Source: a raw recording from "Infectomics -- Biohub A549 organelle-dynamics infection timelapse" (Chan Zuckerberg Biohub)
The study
Live A549 human lung adenocarcinoma cells carrying a fluorescent organelle reporter are filmed over time on Mantis, a correlative label-free and light-sheet microscope, either uninfected, with Zika virus or with dengue virus (MOI 5). The collection was made to record organelle dynamics during infection. With this marker there are 12 uninfected, 6 Zika and 12 dengue fields; this is one dengue field, not chosen for what it shows.

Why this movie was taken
Dengue virus, MOI 5. Top panel: fluorescence, green = G3BP1, a cytosolic protein that gathers in stress granules. The archive lists a viral sensor (magenta), but this well shows only background there, so no channel reports which cells are infected. Bottom panel: label-free phase of the same field, one plane. 0.183 µm per pixel; 44 frames, 27.6 min apart, 4 to 23.8 h after infection (taking the archive's 'hours post perturbation' as the first frame). Fluorescence is a projection that may not span the whole cell depth, shown at gamma 0.7 with fixed contrast; the brightest parts can saturate. Bleaching, drift and focus are uncorrected. Other fields of this well may overlap it.

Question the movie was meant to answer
Does the distribution of G3BP1, or the state of the cells, change over this period after dengue virus was added, and if so when and in which cells?

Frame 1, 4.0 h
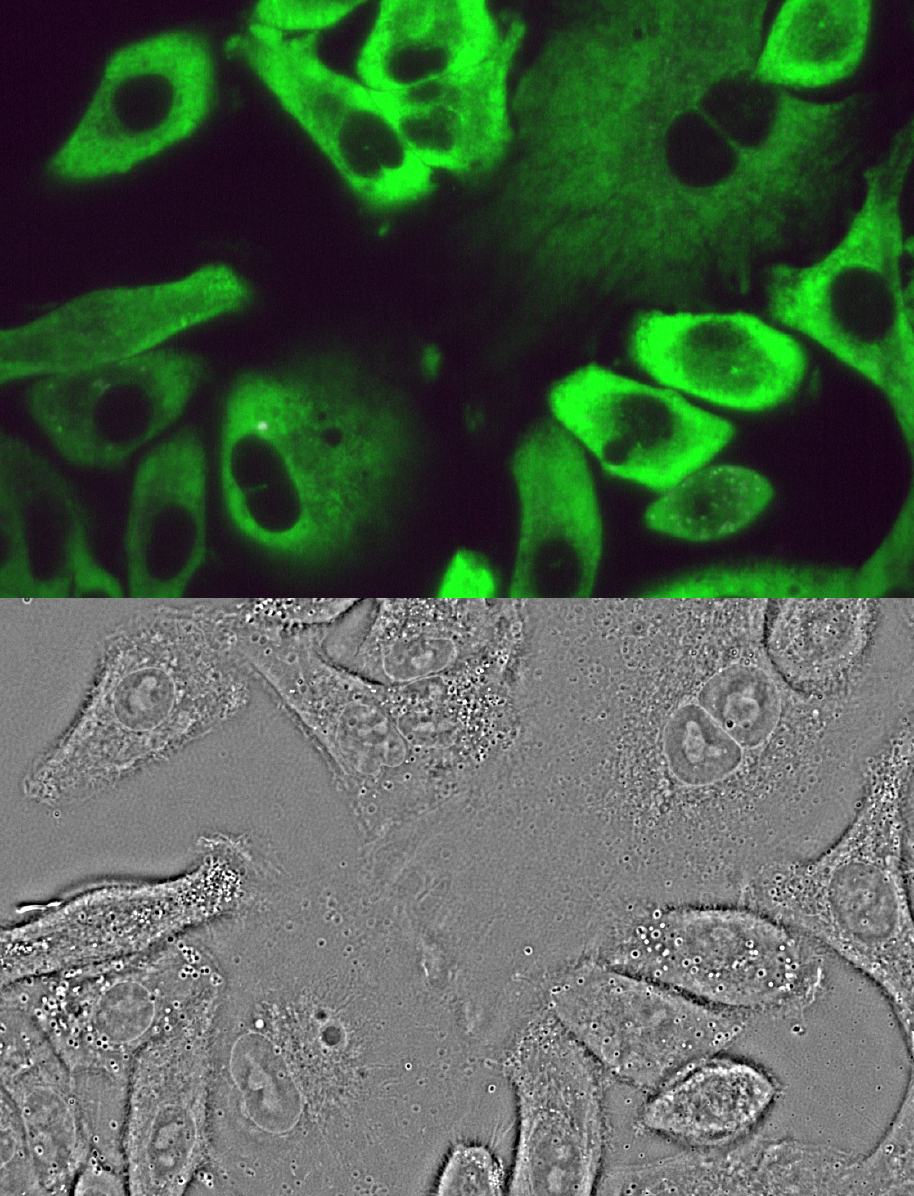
These A549 lung epithelial cells carry G3BP1, an RNA-binding protein that normally stays dispersed in the cytosol. When stress kinases such as PKR phosphorylate eIF2α, translation initiation stalls, and G3BP1 binds the released mRNA and condenses with it into stress granules. Dengue makes double-stranded RNA that can activate PKR, but in other work dengue and Zika suppress eIF2α phosphorylation and granule assembly even while host translation is repressed (PMC5225315), so either a granule response or persistently diffuse G3BP1 would be plausible here. No channel reports infection, so even at MOI 5 no single cell can be called infected.

At 4 h, probably during entry and early replication, most cells look unstressed: G3BP1 fills the cytoplasm smoothly and is largely excluded from nuclei, while phase shows attached cells with intact nuclei and distinct nucleoli. Cells differ widely in G3BP1 signal, probably through both expression and thickness; the very spread cell with two closely apposed nuclei is dim at its thin margins. Refractile vesicles or lipid droplets crowd some cells.

One small, compact, phase-dense cell beside the bright pair differs, with many fine puncta over dimmer diffuse G3BP1. Many of them coincide with puncta in the other channel, so they are probably autofluorescent lysosomes rather than stress granules. Its rounded shape could mean stress or recent division.

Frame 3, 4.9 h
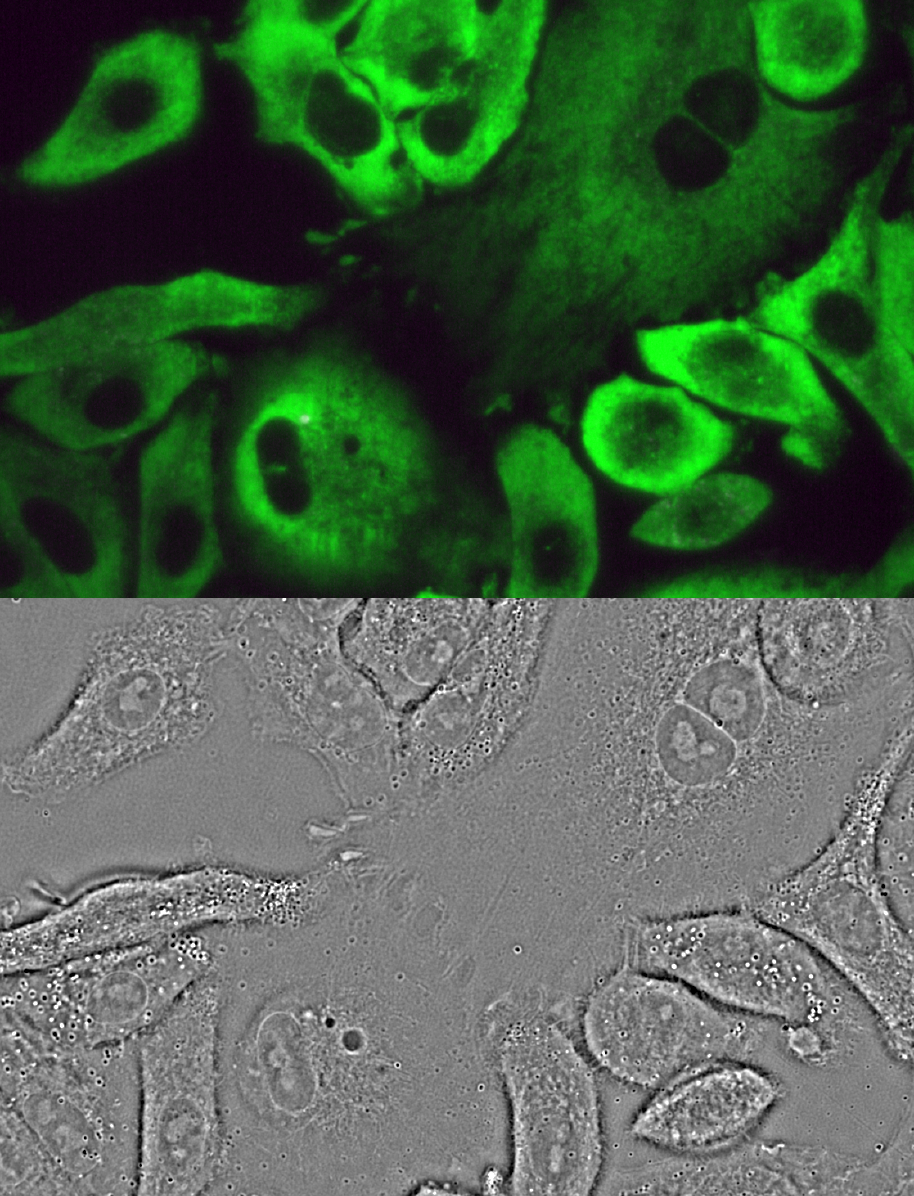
The cells are mainly moving and reshaping, and no new stress-granule response appears. G3BP1 stays smooth in the cytoplasm and largely out of nuclei, as expected if stress signalling is not broadly active, though infected cells with a still-silent or suppressed stress response would look the same.

The elongated cell pushes its tip forward. One of the bright pair draws in its corners and becomes rounder, while its neighbour spreads a thin, G3BP1-poor protrusion by 4.5 h that is a small compact lobe at 4.9 h. This is probably ordinary actin-driven protrusion and retraction, since the nuclei stay intact and the cells remain attached. G3BP1 brightening where cells thicken need not mean more protein.

In the small compact cell, the puncta fade rather than multiply, leaving mostly diffuse signal. Those that remain still coincide with puncta in the other channel, so autofluorescent lysosomes shifting position or focus explain them better than dissolving granules. The cell stays compact without dividing or blebbing, so its state remains unexplained.

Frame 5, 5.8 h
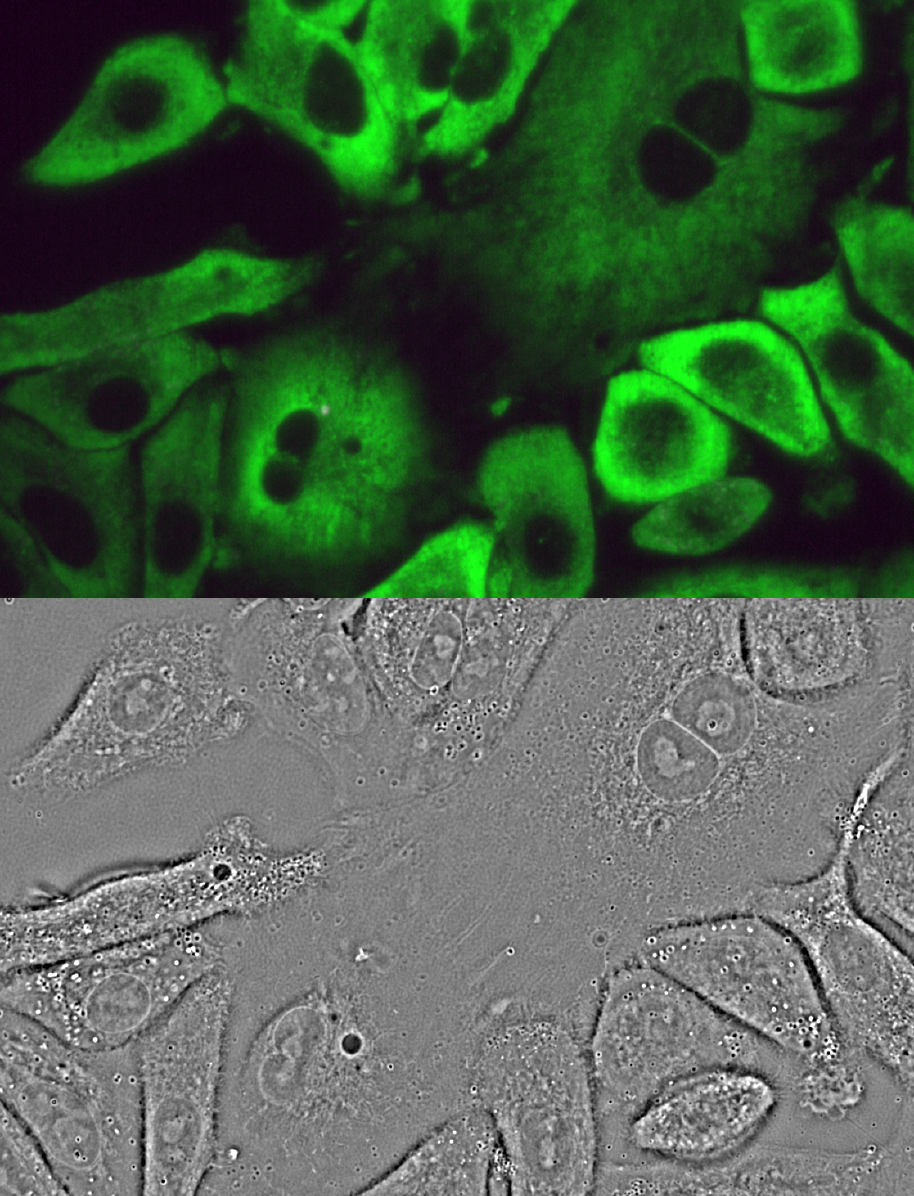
G3BP1 still shows no sustained condensation, so the cells give no sign of a broad granule response; they are mainly crawling and remodelling. The cell beside the bright pair pulls back its long process, leaving a thin phase-visible tail with little G3BP1, probably a retraction fibre. The bright pair flatten against each other, and a bright neighbour moves in from below. The very spread cell's ragged margin briefly pushes toward the elongated cell at 5.4 h, then thins again.

In the round spread cell, the short G3BP1 streak that has crossed the middle of the nucleus since 4.0 h now spans its full width as the nucleus pinches into two lobes. The nuclear outline stays intact and the cell stays flat, so this is not mitosis; a deepening nuclear fold or two shifting, apposed nuclei could explain it.

The elongated cell gains a phase-dark, G3BP1-excluding body, like the one already in the round cell, perhaps a macropinosome or other vacuole. Nothing links it to infection. The small compact cell remains compact, with mostly diffuse G3BP1.

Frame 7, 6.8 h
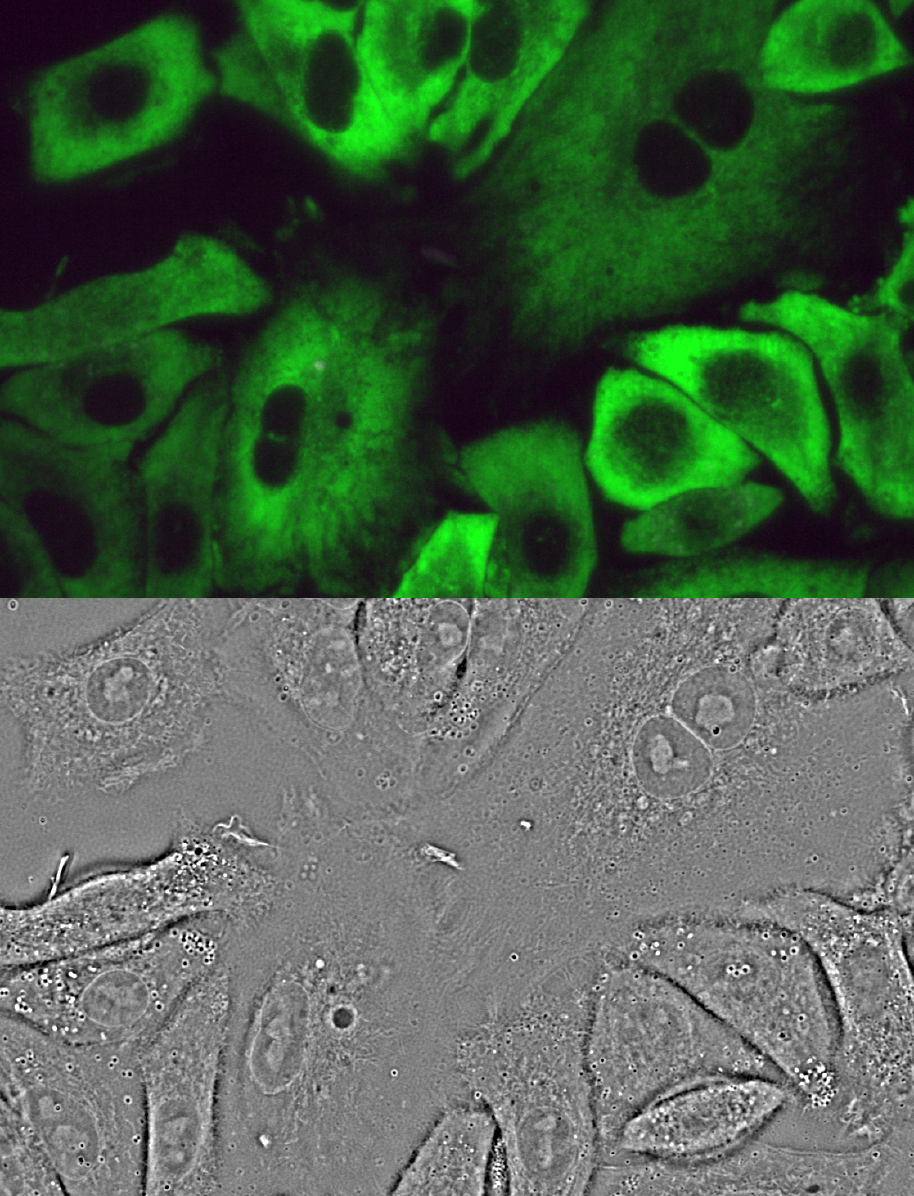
The cells keep crawling and reshaping while G3BP1 remains diffuse, so there is still no sign of a broad stress-granule response. A few faint puncta near the nucleus of the right-hand bright cell neither enlarge nor multiply, making sustained condensation unlikely. Early infection or viral suppression of granules could look the same.

The round spread cell elongates and pushes toward the upper group while the very spread cell's margin thins nearby. In the round cell, the G3BP1 band between the nuclear lobes narrows within one continuous nuclear outline; this favours a relaxing nuclear fold over two separate nuclei.

The right-hand bright cell's vesicle-rich lobe joins its tapered rear by 6.8 h, and its neighbour replaces the thin tail with a broad, ruffled edge. The upper-left cell also broadens, consistent with active actin remodelling.

The elongated cell's dark vacuole is gone by 6.3 h, having collapsed, fused or left the focal plane; the round cell's persists.

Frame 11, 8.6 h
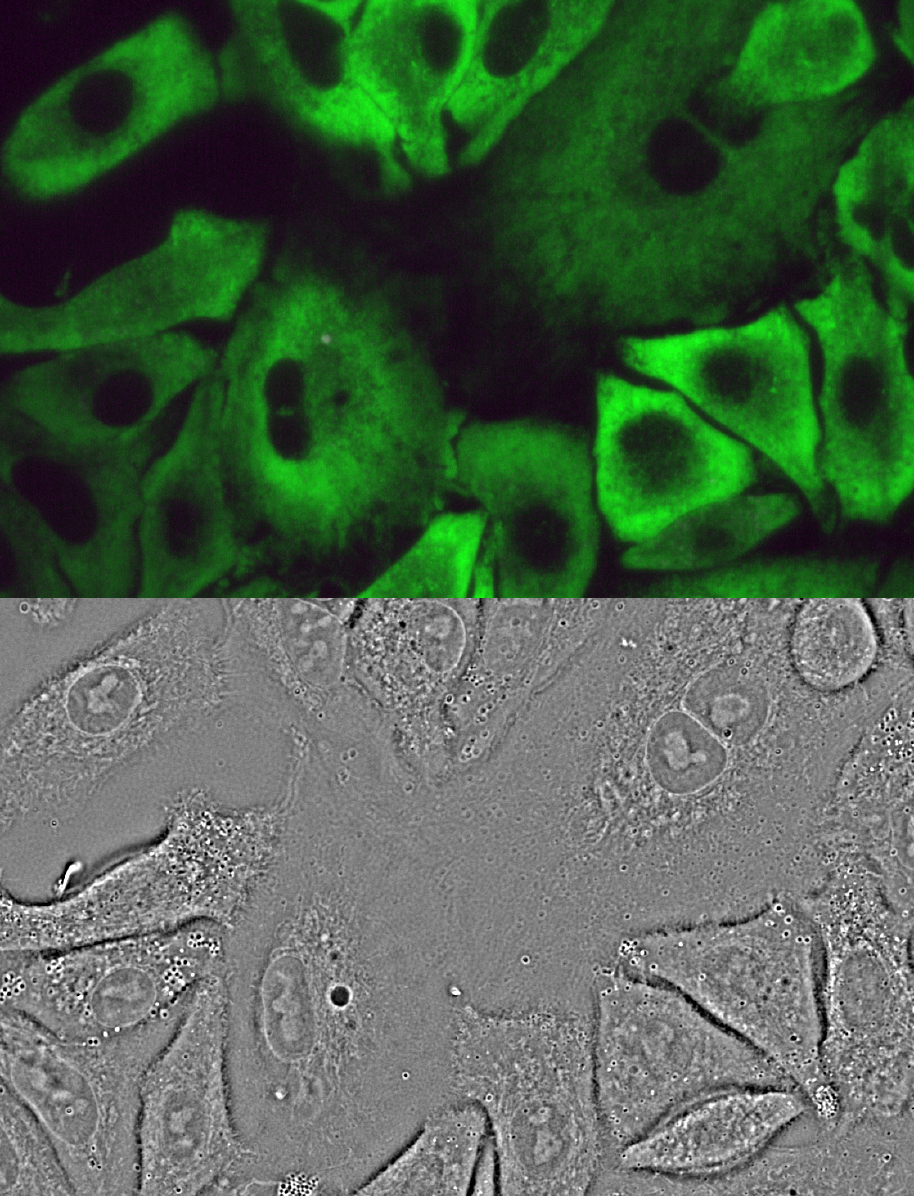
The cell at the upper right, above the very spread cell's paired nuclei, pulls in and rounds, probably without dividing. Between 8.1 and 8.6 h it becomes a sharp-edged sphere in phase and its G3BP1-poor nuclear area fades, but a paler nuclear patch remains and no chromosome plate is visible. The fading builds gradually from about 7.7 h, so G3BP1 above or below a nucleus in a thickening cell explains it better than nuclear envelope breakdown; early mitosis or rounding under stress is not excluded. Its G3BP1 overlaps one paired nucleus, making that nucleus look smaller although phase shows it intact.

Elsewhere G3BP1 stays diffuse. The right-hand bright cell's few puncta remain sparse, so sustained granule assembly is still not evident. That cell becomes triangular with a narrowing, vesicle-tipped tail, while its partner's small protrusion at 7.2 h retracts by 7.7 h. The upper trio extends toward the gap, and another cell enters from the right.

The round cell's nuclear fold persists, so my earlier suggestion that it was relaxing is not supported; its dark vacuole also remains.

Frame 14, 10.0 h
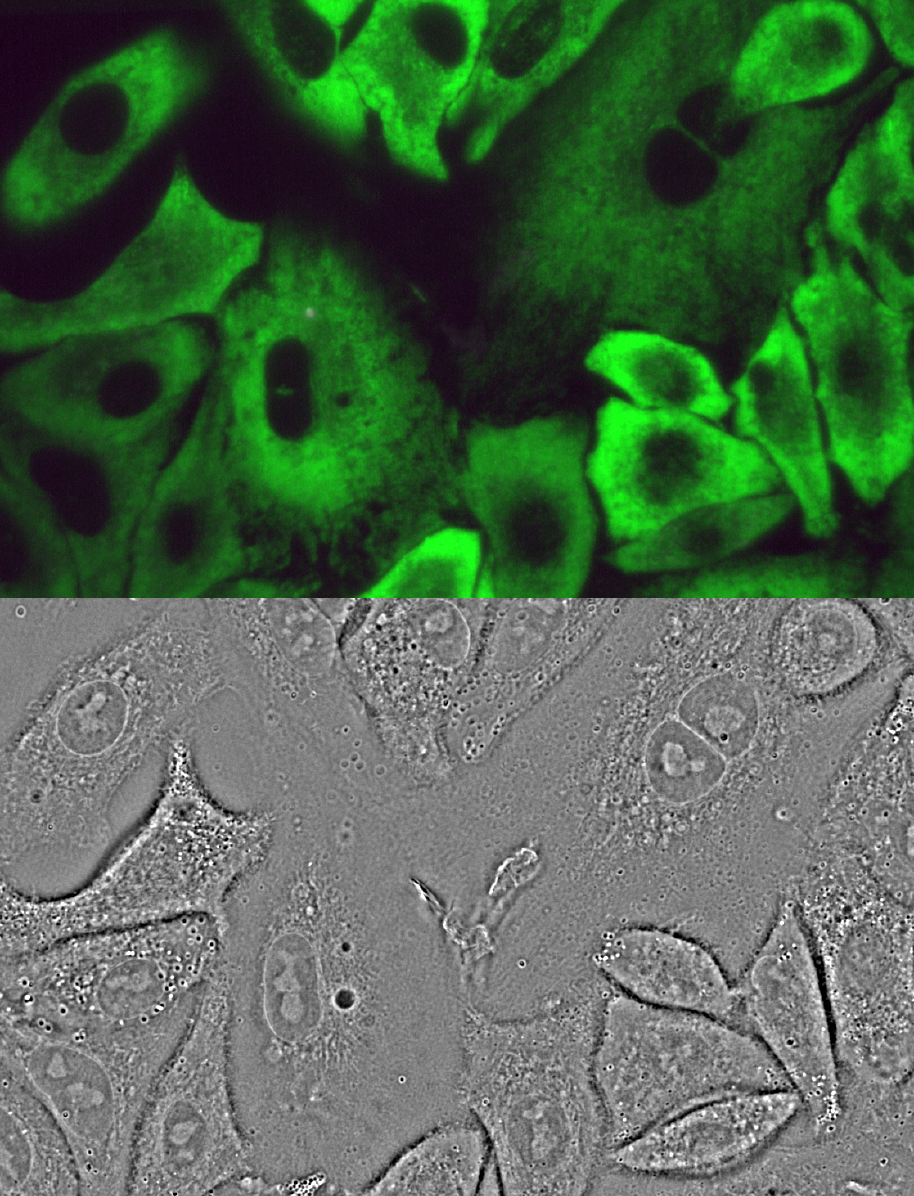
The right-hand bright cell divides, so at least this cell still completes the cycle. Between 8.6 and 9.1 h it rounds up and loses its nuclear dark area, as expected when nuclear envelope breakdown lets G3BP1 mix through the cell. By 9.5 h two daughters hold small, curved G3BP1-poor nuclei, showing that nuclear envelopes are re-forming and excluding cytosolic protein. At 10.0 h they have spread toward the parent's former corners, probably guided by retained adhesions, and a small phase-visible junction between them is probably the midbody. G3BP1 stays diffuse throughout, and the parent's sparse puncta do not become lasting granules.

The upper-right sphere shows one well-bounded nucleus at 9.1 h, and nucleoli are clear by 10.0 h as it flattens. With no sister cell, it probably rounded and respread without dividing, and its flattening argues against death.

In the round cell, the band across the nucleus shrinks to a short streak, so the fold may be relaxing after all. Infection status remains unknown.

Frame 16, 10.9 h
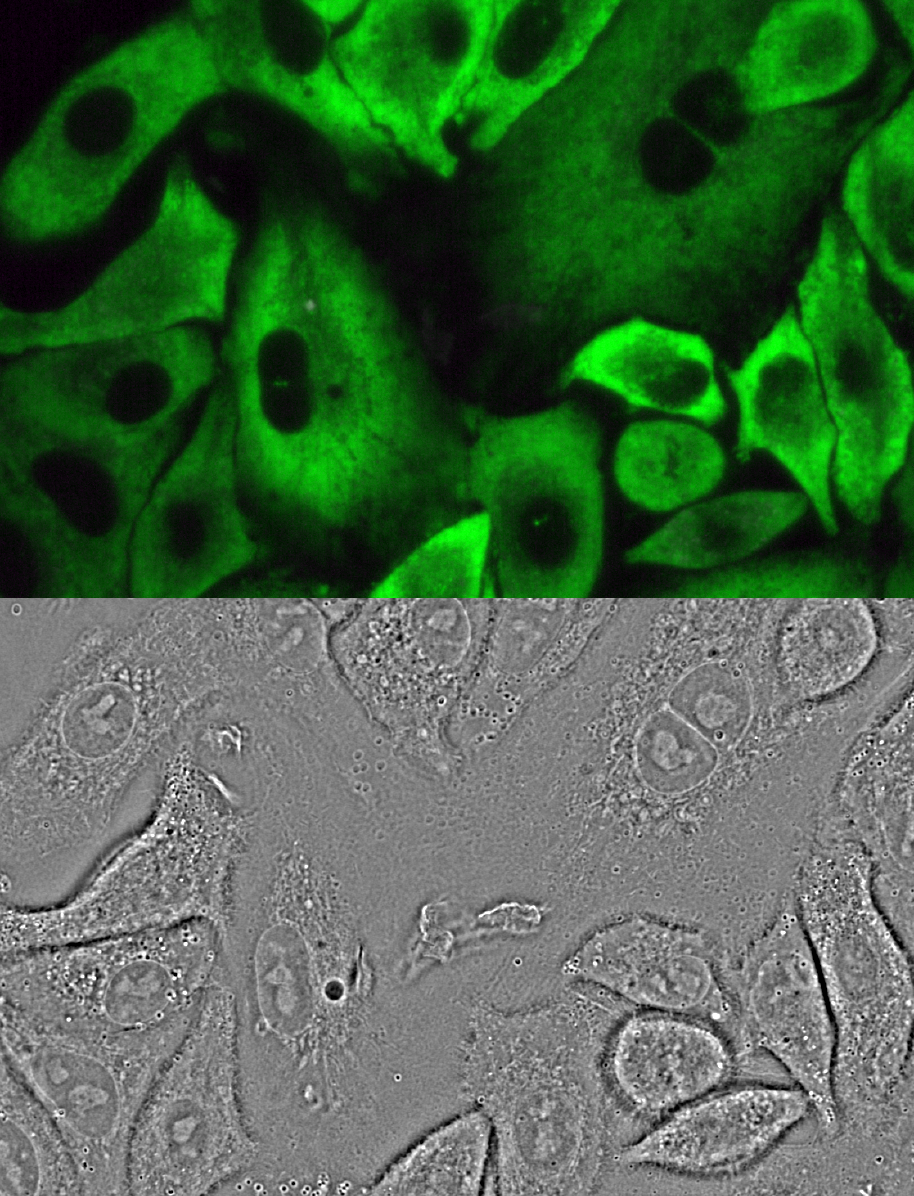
The left cell of the original bright pair now enters mitosis, a second G3BP1-bright cell to keep cycling. It is still spread with a clear nucleus at 10.4 h. By 10.9 h it has become a smooth sphere, and thin phase-visible strands beside it are probably retraction fibres marking its former attachments. G3BP1 fills it except for a small, irregular central patch, probably condensed chromosomes, as expected after nuclear envelope breakdown. Its signal dims, perhaps because the protein mixes into the nuclear volume or part of the taller cell lies outside the projection.

Its neighbour's two daughters separate further and keep spreading as their G3BP1-poor nuclei enlarge, consistent with nuclear import and chromatin decondensation in early G1.

Elsewhere G3BP1 stays diffuse. The round spread cell's ragged margin smooths as it elongates. A new short streak across the nucleus of the cell left of the mitotic one resembles the round cell's persistent fold, so it is probably a cytoplasm-filled nuclear fold rather than a granule.

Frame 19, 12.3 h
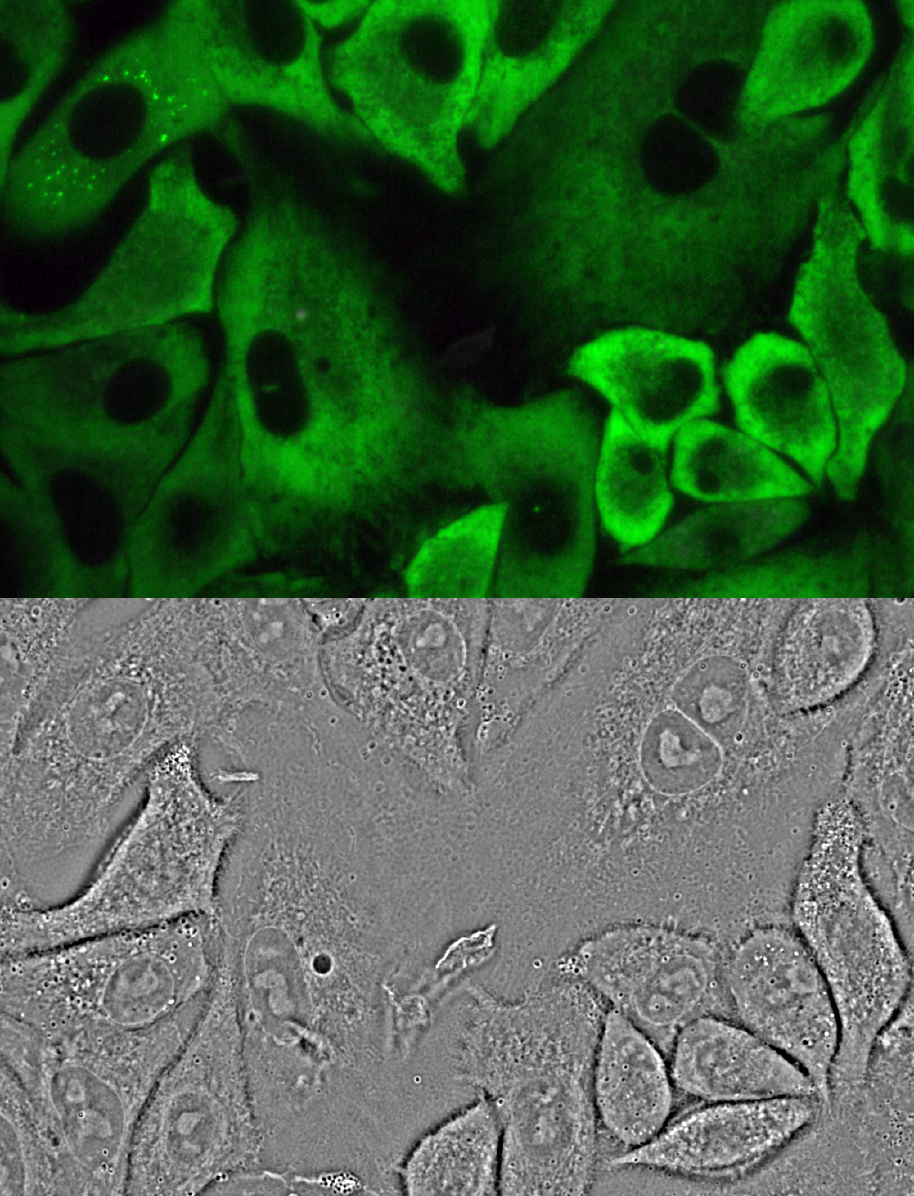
The upper-left cell assembles G3BP1 granules, the first clear and sustained condensation here. Its G3BP1 is smooth at 10.9 h, but by 11.4 h about 0.65 µm puncta dot the cytoplasm on both sides of the nucleus and persist through 12.3 h. Assembly within one 27.6 min interval fits a threshold response. They could be stress granules, formed when stalled translation releases mRNA that condenses with G3BP1. They could also be RNase L-dependent bodies: in other work on A549 cells, dsRNA mainly yields these small G3BP1 bodies, which do not need PKR (PMC7008361), and dengue-infected A549 cells often activate RNase L (PMC8177694). G3BP1 alone cannot separate the two. The cell stays spread with an intact nucleus, and its cytoplasm dims little more than that of its neighbours, so recruitment takes too little of the protein to see. Infection is unreported and another stress could act, but uninfected fields show no such rise. Neighbours keep G3BP1 diffuse, so the response is cell-specific.

The rounded cell divides by 11.4 h into two daughters joined by a phase-visible bridge, probably the midbody. They widen, and their nuclei increasingly exclude G3BP1.

The new nuclear streak shrinks to a dot, consistent with a closing fold.

